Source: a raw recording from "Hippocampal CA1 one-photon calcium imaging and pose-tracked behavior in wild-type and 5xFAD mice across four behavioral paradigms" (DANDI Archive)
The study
A data collection of miniscope recordings from mice in open fields (plain, floor-patterned or with objects) and a contextual fear task, made for asking how CA1 cells represent place, movement, objects and context across days, genotypes and treatments.

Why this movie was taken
It is one of many routine recordings, not chosen for what it shows. Wild-type female mouse H39, 8 months old, freely explores a 44 x 44 cm arena with four fixed objects, day 2 of 4. Dorsal CA1 is imaged through a GRIN lens; virally expressed GCaMP6s brightens as calcium rises in active neurons. Left: fluorescence at fixed contrast. Right: local rise above each pixel's 30th percentile, diffuse background removed, black 0 to white +32.9%; field-wide changes show only on the left. Ten raw frames are averaged per frame (about 0.34 s); 178 frames, 0-59.43 s, starting 448 s into the session; 2.53 µm per pixel. Motion was corrected rigidly; bleaching was not. The animal is not shown. Scored behaviour: motionless 4.0-7.5, 9.3-11.5, 19.2-21.9, 26.7-28.4 s; at object 3 29.7-32.5 s; at object 2 40.9-43.1 s; rearing 41.4-42.3, 44.1-44.6, 58.8-59.4 s. Speed averages 0-7 cm/s per 2 s bin.

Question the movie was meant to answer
Which CA1 cells change in calcium signal, when, and does this relate to the animal's place, movement or object visits?

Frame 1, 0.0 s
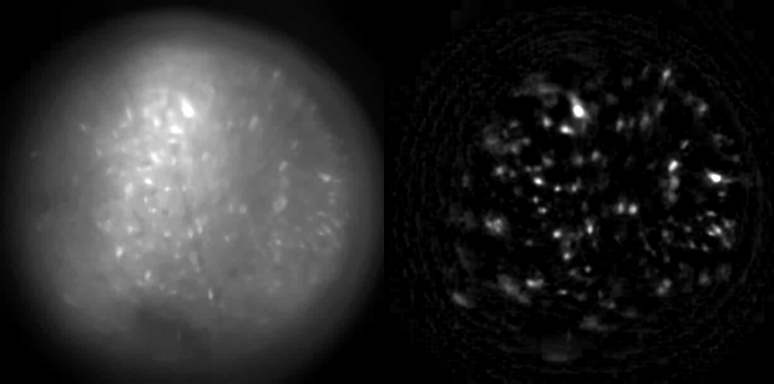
The pyramidal cells of dorsal CA1 form a thin sheet that the GRIN lens views from above, so each compact spot is probably one soma, and the fine dark lines crossing the tissue are probably blood vessels absorbing light. The CAG promoter is not specific to pyramidal cells, so some spots may be interneurons. CA3 and entorhinal inputs, shaped by local inhibition, drive these cells. When one fires, especially in bursts, calcium enters through voltage-gated channels, binds GCaMP6s and raises its fluorescence. The sensor decays over about a second or more, so each signal reports recent spiking, smoothed in time. In other recordings, many CA1 cells fire at particular places, and some depend on movement or objects. Here the question is which cells become active as H39 moves, pauses and visits objects she may remember from the day before.

At this moment H39 is almost still in a corner, yet dozens of cells stand above their own baselines. Only a few do so strongly, including two close neighbours and several isolated cells on the far side of the field, so running is unlikely to be what drives them now. The brightest tapers to one side, perhaps a proximal dendrite, an overlapping cell or lens aberration. Broader hazy patches are probably out-of-focus cells or neuropil. One frame cannot separate a fresh transient from a decaying one, but the session has already run for over seven minutes, so fast bleaching is unlikely to explain them.

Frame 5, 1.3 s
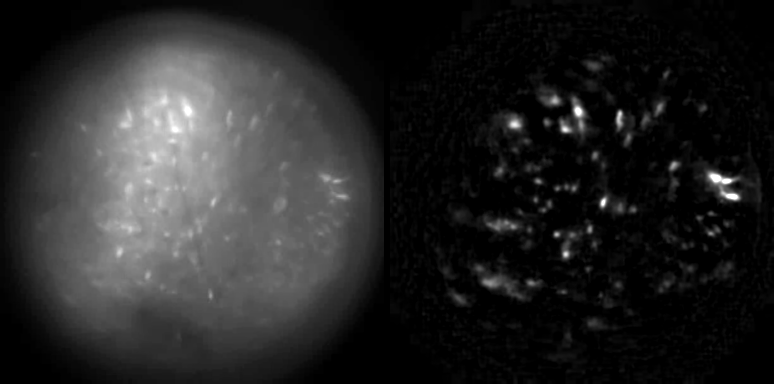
A small group of neighbouring CA1 cells near the lens edge has become strongly active, although H39 is barely moving. One cell there was already bright; a second rises by 0.3 s, a third spot beside the first stands out by 0.7 s, and all are still high at 1.3 s. Such fast, sustained rises probably reflect bursts or repeated spikes summing in GCaMP6s. Shared input could recruit them together, but scattered light, or one cell's processes counted as several spots, could exaggerate the group. Nearer the centre, another cell switches on by 0.3 s and stays bright, as the adjacent pair fades.

The pair's loss within about a second fits transients decaying as calcium is cleared, too fast for bleaching. The diffuse glow of the whole field also falls by nearly a tenth, probably because neuropil and out-of-focus cells are less active, so these onsets run against the general trend. H39 averages 0 cm/s in a corner here, even though no pause is scored, so locomotion is an unlikely trigger. Her position in that corner, arousal or small head movements remain possible; in head-fixed mice, CA1 place cells go on encoding location during immobility (PMC13400744).

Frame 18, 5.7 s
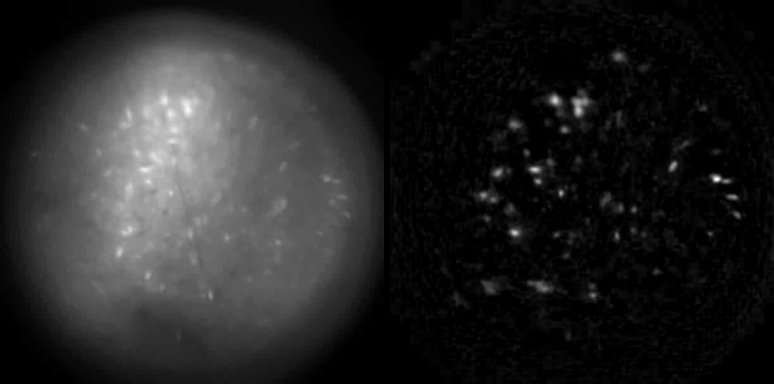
CA1 activity thins out while H39 stays almost still in the corner, and a partly different set of cells stays active or switches on. The cell near the centre peaks around 1.7-2.0 s and fades over the next few seconds, and many weaker cells on the lens-edge side fall toward baseline. The edge group dims more slowly, suggesting continued spiking or slow clearance of a large calcium load. A cell just inward of it, already bright at the start and fading, flares again by 3.4 s and then declines.

The diffuse glow drops by about 12% in the first 3 s, before the pause scored at 4.0 s. H39 averages only 0-1 cm/s in the same corner throughout, so braking from a run or leaving a place does not explain the fall. Activity left over from earlier movement could be running down, or arousal could be easing. In other recordings, CA1 calcium events are rarer at rest than during running (PMC10641898).

Yet by 5.0 s several cells on the opposite side, and a cluster above them, have brightened, and another lights by 5.7 s. Bleaching cannot explain those gains; they may be cells active at rest or tuned to this corner, but one pause cannot separate the two.

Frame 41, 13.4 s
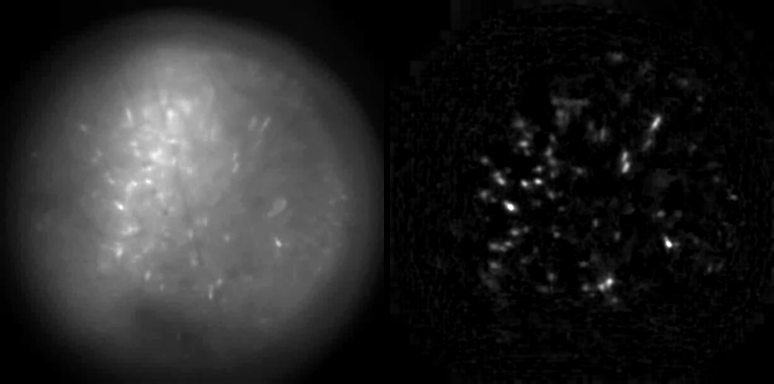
CA1 keeps handing activity from one set of cells to another while H39 stays in the same corner, averaging no more than 1 cm/s. The cluster that lit during the first stop stays bright past its end at 7.5 s, then fades slowly through the second and is weak by 13.4 s. The lens-edge group also sinks toward baseline. Because her place and speed hardly change, neither explains this turnover easily; spontaneous bursts, sharp-wave ripple activity, arousal, or head and body movements on the spot could.

Across the field from that edge, one cell rises from about 6.0 s, is strongest around 10.7-12.4 s and remains bright, and another near it switches on between 7.7 and 8.1 s and also lasts, so both probably keep spiking. A third starts at 9.4 s, as the second pause begins, peaks near 10.1 s and fades by about 12.4 s. Its onset comes at rest, so immobility does not prevent new firing.

Several separate cells brighten between 12.1 and 13.4 s, after the second pause ends at 11.5 s. She is still in the corner at about 1 cm/s, so small movements or preparation to leave are likelier causes than a new place.

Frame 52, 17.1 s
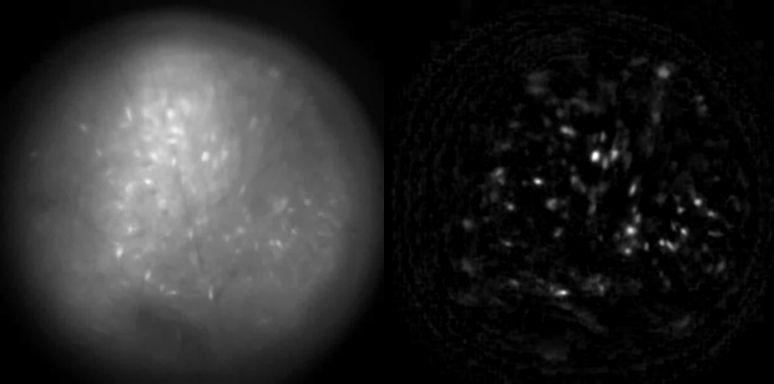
CA1 recruits new cells one after another as H39 leaves the corner at 14.1 s and speeds up along the wall, to about 5 cm/s. The cells brightest at 13.4 s dim within about 1.5 s. Two neighbours near the centre rise by 14.1 s, the cell beside them flares by 14.8 s and stays strong through 16.5 s, and an elongated cell nearby peaks around 15.4-15.8 s. On one side of the field, a single active cell gains neighbours over the same period. A further cell between that group and the centre starts by 16.5 s and is bright by 17.1 s.

The diffuse glow of the tissue climbs by roughly 8% over these seconds, although the number of strongly active cells hardly changes. This may be neuropil and out-of-focus activity growing with movement; blood flow or light delivery could contribute.

The staggered order suggests separate bursts rather than one shared event. In other recordings, place cells fire in sequence as an animal crosses their fields, and her departure from the corner makes that plausible here, though internally generated sequences could also do it. No object visit is scored. Faint vessel-like and rim signals by 17.1 s make the weakest new spots less certain.

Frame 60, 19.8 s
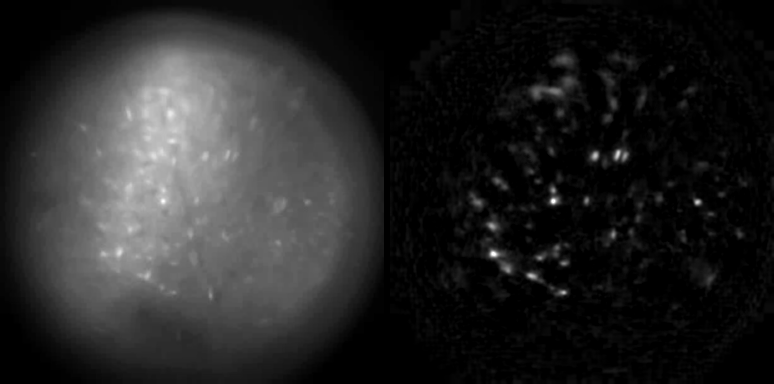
CA1 passes activity to another set of cells as H39 crosses into the centre zone at 17.2 s and then comes to rest there. Beside the central cell that has been active since about 14.8 s, two close neighbours brighten by 18.1 s, peak around 18.5-18.8 s and begin to decay. Two cells nearby also stand out by 18.1 s: one fades within about a second, as after a brief burst, while the other stays strong to 19.8 s, probably through continued spiking. The group that gained members on one side of the field sinks toward baseline, leaving one clearly active cell.

These changes precede the scored pause at 19.2 s, so immobility cannot have started them; arriving in the centre, or slowing from 5 cm/s to near zero, could. A cell on the opposite side, bright by 19.5 s, also begins before the pause, building from about 18.5 s. Only its neighbour, just rising at 19.5-19.8 s, starts once she is still.

The diffuse glow begins to fall from about 18 s, as she slows. Signals also line up along a dark border. No clear tissue displacement accompanies them, so cells beside a vessel or tissue edge are more likely than a focus change.

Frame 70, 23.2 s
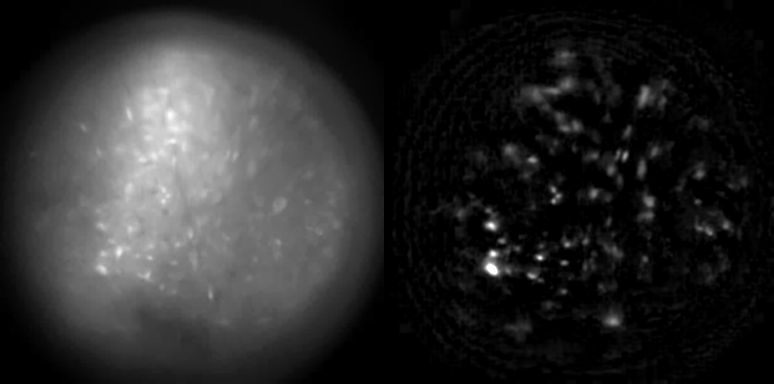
CA1 quiets during the pause in the centre zone, then re-engages broadly as H39 stirs and heads for the wall at 22.8 s. The three cells near the centre that were active before she stopped decay slowly, and by 20.8 s few cells remain strong, as expected if movement-related drive weakens. The quieting is not complete: the cell just beginning at 19.5 s flares by 20.5 s and stays bright, so immobility does not silence every cell.

A cell nearer the centre switches on between 21.2 and 21.5 s, before the scored pause ends at 21.9 s, perhaps with movement preparation or a small unscored movement. After that, activity spreads: between 20.8 and 23.2 s the number of bright spots about doubles, and one in the lens-border group becomes the brightest of all. Renewed theta-paced input, or the change from centre to wall, could recruit them.

The whole field also brightens by about 15%, over dark tissue as well as over cells. That fits neuropil and out-of-focus activity spread by scattered light, though blood flow or illumination could add to it. A tissue shift of about 0.7 µm accompanies it and may sharpen the weaker spots, but it is too small to explain the brightest cells.

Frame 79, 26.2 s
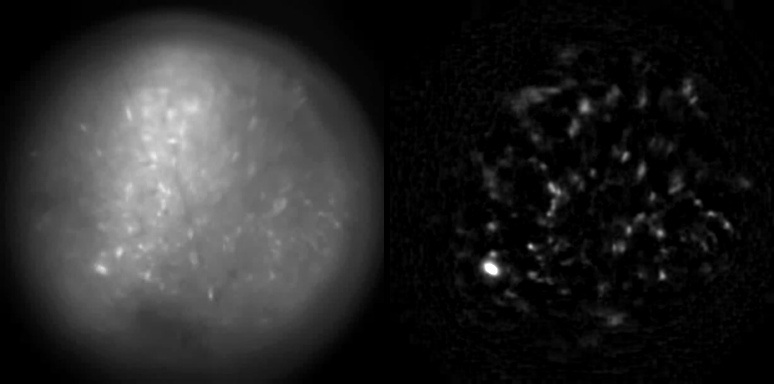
CA1 lets its broad re-engagement lapse within a few seconds as H39 settles into a corner, leaving one cell firing strongly and a few others in brief turns. The lens-border cell keeps growing to about 24.2-24.8 s and is still by far the brightest at 26.2 s, so it probably continues to burst; a large calcium load clearing slowly, perhaps with sensor near saturation, could prolong its tail. A cell on the far side of the centre from it flares by 24.2 s and dims by 24.8 s, like a short burst. A chain of spots near the centre strengthens by 24.8 s and fades only partly. A slender cell beyond it is strong from 24.8 to 25.5 s, then weakens; it also fired around 12.4 s, when she was likewise in a corner, but whether it was the same corner is unknown.

The decline starts around 24.0-24.7 s, close to her entry into the corner at 24.6 s and well before the next scored pause at 26.7 s. She averages only about 2 cm/s, so the change of place or slowing fits better than immobility itself. The diffuse glow also recedes by about 9%, consistent with waning neuropil activity; as that haze clears, fine vessel-like lines stand out by 26.2 s.

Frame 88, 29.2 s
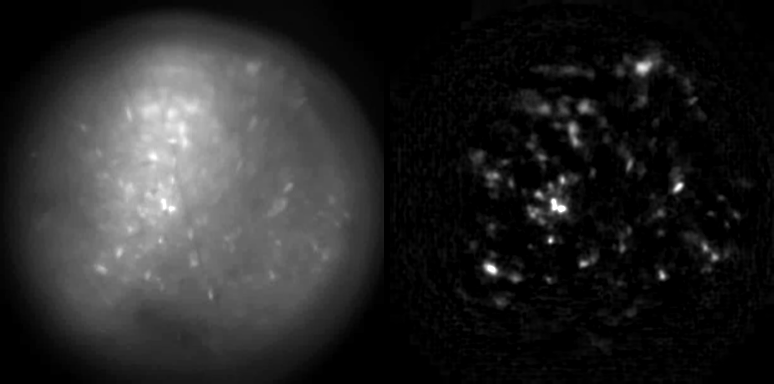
CA1 quiets during the pause in the corner, then re-engages as H39 starts to leave it, as it did after 21.9 s. The lens-border cell decays only gradually, and the central chain of spots weakens by 28.2 s. Two cells go against this trend: a slender cell across the field is bright by 26.9 s, and a small cell below the chain by 27.2 s. Both begin to rise at 26.2-26.5 s, just before the scored pause at 26.7 s, so stillness did not start them. The slender cell, however, rises again at 28.2 s, within the pause, which fits fresh spiking at rest. Both are still bright at 29.2 s, but sensor decay alone could carry them that far.

Once the pause ends at 28.4 s, a central group rises modestly by 28.9 s, and two adjoining spots within it flare by 29.2 s, while a cell near the far rim also switches on. Such fast gains fit fresh bursts; scattered light may enlarge the central group. They begin in the corner and are strong as she reaches the wall at 29.2 s. The repeat supports movement-related drive, but a new place, or approach to object 3, whose visit is scored from 29.7 s, could also explain these onsets.

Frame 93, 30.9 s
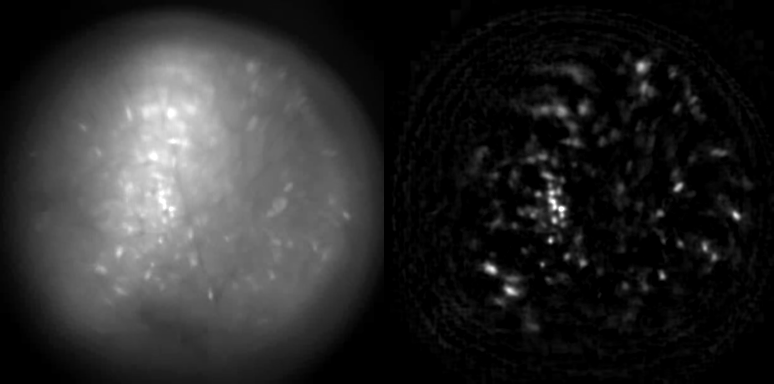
CA1 turns over part of its active set as H39 starts the scored visit to object 3 at 29.7 s, without an obvious population-wide surge. The two adjoining central spots that flared as she resumed moving stay strong to 29.5 s, then shrink and dim, while the slender cell across the field also fades; both fit spiking that is easing as calcium clears. Meanwhile, a cell near the lens border, beside one already bright, builds from 30.2 s and is strong by 30.6-30.9 s, and another at the opposite side rises over the same last second. These two follow the start of the visit, so object, place or investigatory drive could recruit them, but one visit cannot separate these.

Around the fading central pair, a row of small spots emerges by 30.9 s. It could be neighbouring cells firing, but vessel-like lines and rim ripples appear alongside, so a focus or position shift probably sharpens or creates some of it.

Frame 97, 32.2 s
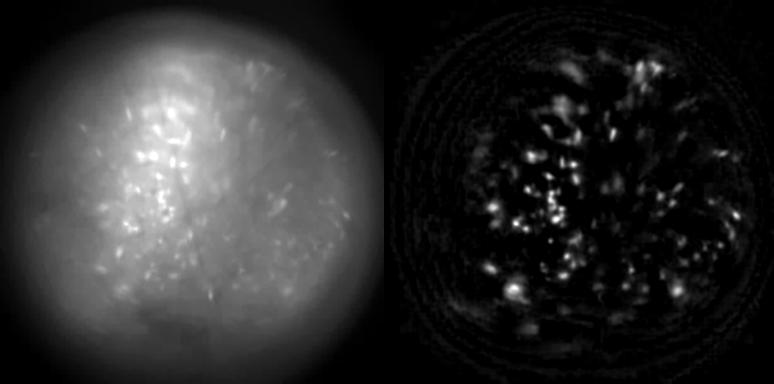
CA1 now recruits cells broadly as H39 stays at object 3, so the population response that was missing at first builds more than a second into the visit. A slender cell beyond the centre flares by 31.2 s and eases by 32.2 s. Two cells on the lens-border side strengthen by 31.6 s, and further small groups on both sides of the central row join by 31.9-32.2 s. The lens-border cell recruited earlier keeps brightening while its neighbour dims. These staggered onsets fit separate bursts; investigation of the object, small movements, or her place beside it could drive them.

The central row outlasts the initial vessel-like pattern, and its spots strengthen and fade at different times, which makes active neighbouring cells more likely than I first suggested. Curved bands around a dark gap could be neuropil or out-of-focus cells bordering a vessel, but a focus shift may still inflate the weakest of these gains.

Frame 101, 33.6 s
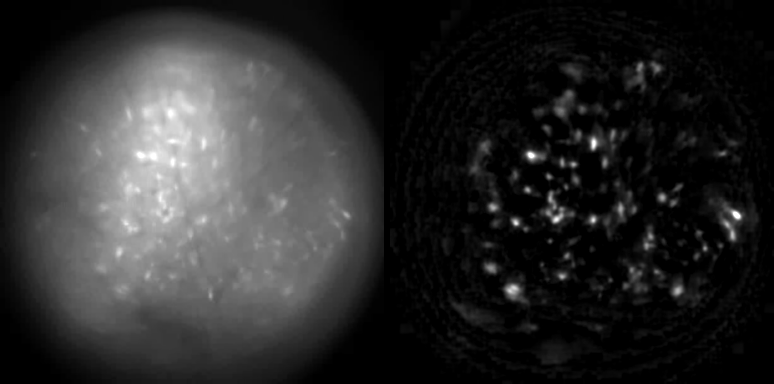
CA1 swaps active cells as H39 ends the scored object 3 visit at 32.5 s and enters the centre zone at 32.6 s: the recruitment peaks right around this switch, then much of that set wanes while a few cells begin to fire. The central row and the slender cell beyond it fade gradually, as expected if spiking eases and calcium clears. The diffuse tissue glow also recedes, consistent with falling neuropil activity.

Against this decline, a cell midway across the field peaks around 32.9 s and then dims, like a short burst. One near the central row is just visible at 32.9 s, strong by 33.2 s and then weaker, while another above it emerges by 33.2 s and flares by 33.6 s. Two slender neighbours at the lens border, already active during the visit, keep strengthening, so object contact alone does not explain them. These gains follow her arrival in the centre, so a new place or loss of the object fits their timing; she was already moving at 3-4 cm/s, so a restart of movement does not. Hazier spots appearing at 33.6 s, as fine dark vessel lines sharpen, may partly reflect focus.

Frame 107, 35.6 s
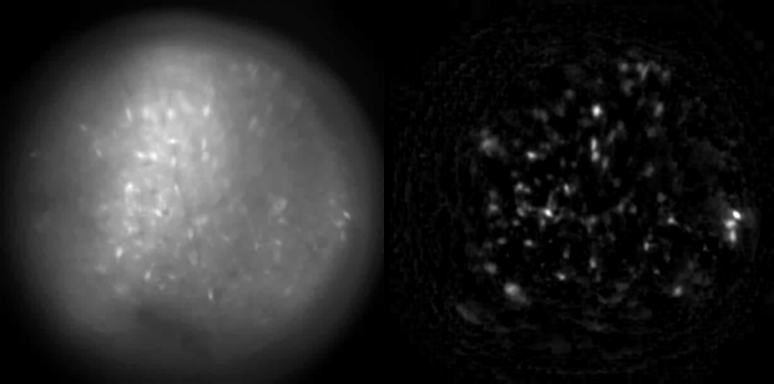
CA1 lets most of the activity recruited around the object 3 visit subside, narrowing it to a few cells that keep firing or start anew while H39 crosses the centre zone. Most spots of the central row and the scattered groups toward the lens border fade steadily through 35.3 s, as expected when spiking eases and calcium clears. One cell in the tight cluster at the row's end goes the other way, standing out by 34.2 s while its neighbours dim, so these are probably separate cells. Beyond the cell that flared at 33.6 s, another switches on by 34.2 s, is strongest around 34.9-35.3 s and remains bright as the first declines. The lens-border pair stays high, probably through continued spiking.

She still averages 3-4 cm/s, so broad quieting does not require immobility; moving away from object 3 or from the wall could cause it.

Several small spots appear together at 35.6 s, soon after she regains the wall at 35.2 s. No measurable tissue displacement or focus change accompanies them, so at least the clearest are probably fresh onsets. One lies exactly where the central cell was active at 14.8-21 s, also beginning along a wall.

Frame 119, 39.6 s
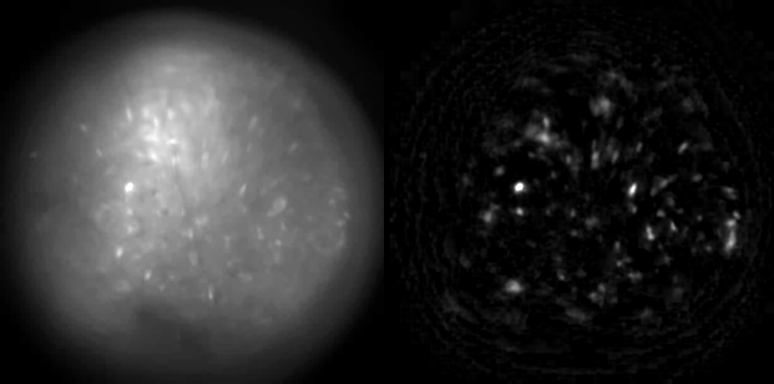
CA1 is now dominated by one cell's strong transient, while cells that fired earlier take brief turns again, before the object 2 visit scored from 40.9 s. Faint at 35.6 s, the dominant cell is strong by 36.3 s, is largest around 36.9 s and still stands out at 39.6 s. A burst followed by continued spiking probably sustains it, though slow clearance of a large calcium load could contribute. The cell below it rises at the same time but dims steadily, as after fewer spikes.

Near the centre, the cell that was active from 14.8 s flares again by 36.3 s and decays over about 3 s; a close neighbour follows, strongest at 38.3 s. In the lens-border group, one cell fades while an elongated one outlasts it. At 39.6 s a separate cell between centre and border flares: it is the elongated cell that peaked at 15.4-15.8 s. H39 was moving along a wall when each of these two cells began, both then and now, so they may share a wall-related or place signal, but her exact path is not given and two passes could agree by chance. Object contact has not yet been scored; she averages about 6 cm/s from 38 s. A broadening hazy patch may be neuropil or out-of-focus cells.

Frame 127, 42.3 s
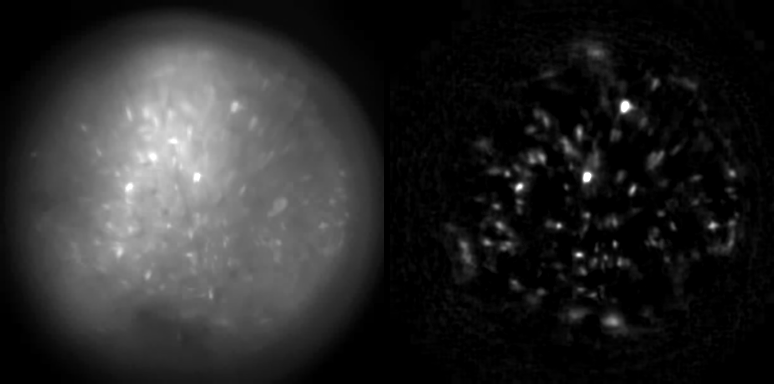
Two CA1 cells begin firing strongly as H39 rears during the object 2 visit, without the broad recruitment that accompanied object 3. One lies near the centre and the other farther toward the rim. Both are only faint at 41.3 s, strong by 41.6 s and still high at 42.3 s, as expected from bursts summing in GCaMP6s. Their onset falls at the start of rearing at 41.4 s, about half a second after the visit began. Rearing, object investigation or a place field could each recruit them, and this single episode cannot separate these.

The number of bright cells does not grow over the visit, and the diffuse glow falls by several percent as she rears, so contact with an object does not by itself recruit the population. Cells active on the approach yield: the long-lasting dominant cell dims, and the cell that flared at 39.6 s stays strong through 41.0 s before decaying, so object contact did not start it. Another spot beside the dominant cell appears by 40.6 s, before the scored visit, and then weakens.

Many small spots, including rows below the centre, sharpen together by 42.0 s. A tissue shift of about half a micrometre with rearing may create some of these, but hardly two isolated, sustained flares.

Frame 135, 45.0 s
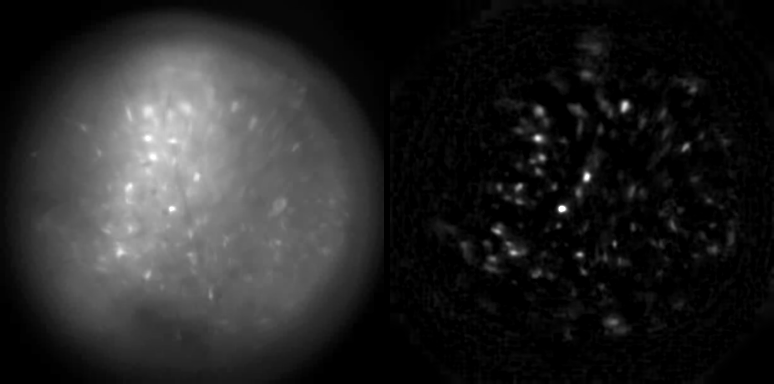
CA1 hands strong firing to a third cell as H39 finishes the object 2 visit. This spot, near the brighter central one, is absent at 42.6 s, intense by 43.3 s and still high at 45.0 s, so it probably burst and then kept spiking. It began around the visit's end at 43.1 s, between the two rears, so rearing did not start it. It also lies where one of the two adjoining central spots flared at 29.2 s, before the object 3 visit. If it is the same cell, its firing is not specific to object 2; setting off along the wall, common to both moments, is one possibility. A slender cell on the far side starts over the same period but is dim by 45.0 s, like a shorter burst.

The two cells recruited during the first rear shrink gradually as calcium clears. Neither visibly rebrightens during the second rear at 44.1-44.6 s, which weakens simple rearing tuning; object or place drive remains possible. A cell toward the lens border emerges by 44.0 s and strengthens through 45.0 s, starting too close to the second rear to assign a cause.

The rows of small spots below the centre fade after 42.6 s, consistent with a transient tissue shift.

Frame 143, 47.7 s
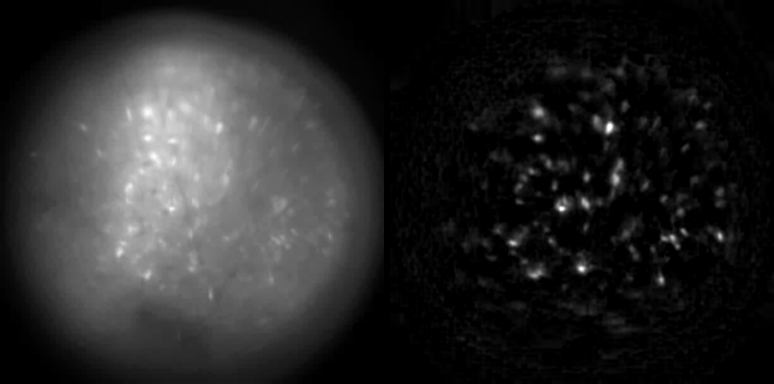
CA1 replaces the cells that fired around the object 2 visit with a new set as H39 breaks into her fastest movement so far, about 7 cm/s, and crosses the centre zone from 46.1 to 47.1 s. Just before this, activity reaches a low point: few cells are bright around 45.7-46.0 s, and the diffuse glow dips. The cell nearer the rim and one of the two bright central cells fade from 45.3 s, as expected when spiking eases and calcium clears. The other central cell stays intense to 46.7 s, well after the visit and both rears, then shrinks, so object contact alone does not explain its sustained signal.

A cell between the centre and the rim is faint at 46.3 s but strong by 46.7 s and still high at 47.7 s, so it probably burst and kept spiking. It starts inside the centre crossing, so running speed or that place could drive it. A cell below the centre follows, visible by 47.3 s and bright by 47.7 s, as she reaches the wall. The diffuse glow recovers by about 8% over the same run. Internally generated sequences remain an alternative for the order.

A cluster across the field also emerges by 46.7 s, but its spots, and an elongated signal bordering a dark gap, appear as vessel-edge detail sharpens, so focus may inflate them.

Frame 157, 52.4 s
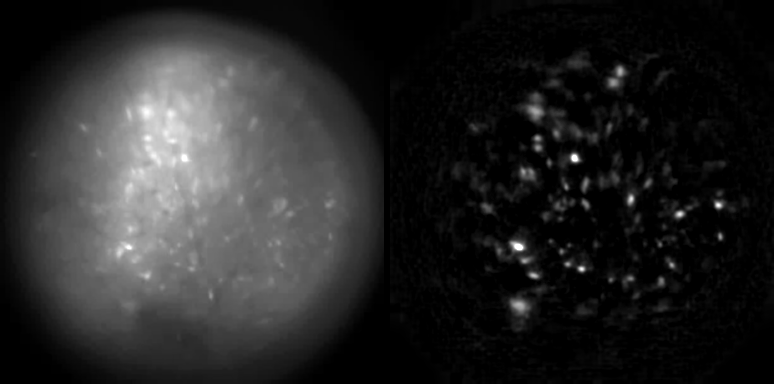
CA1 passes strong firing through overlapping sets of cells, again without a scored pause, rear or object contact. The cell between centre and rim decays by about 50 s, while one near the centre brightens by 48.3 s, stays strong to 50.7 s and then dims. The cell below the centre lasts longer, so it probably kept spiking.

Two later onsets differ in pace. A cell on the lens-border side builds from 50.0 s and is intense by 51.7 s, as if successive spikes were summing, whereas one above the centre is absent at 50.7 s and intense by 51.7 s, suggesting a burst. Place fields entered in turn could produce this order, but so could internal sequences.

A rosette of small spots beside the central cell rises and fades with it: shared input to neighbours, or scattered light, could explain that. A hazy patch near the dark border persists from 48.3 s, probably out-of-focus cells or neuropil.

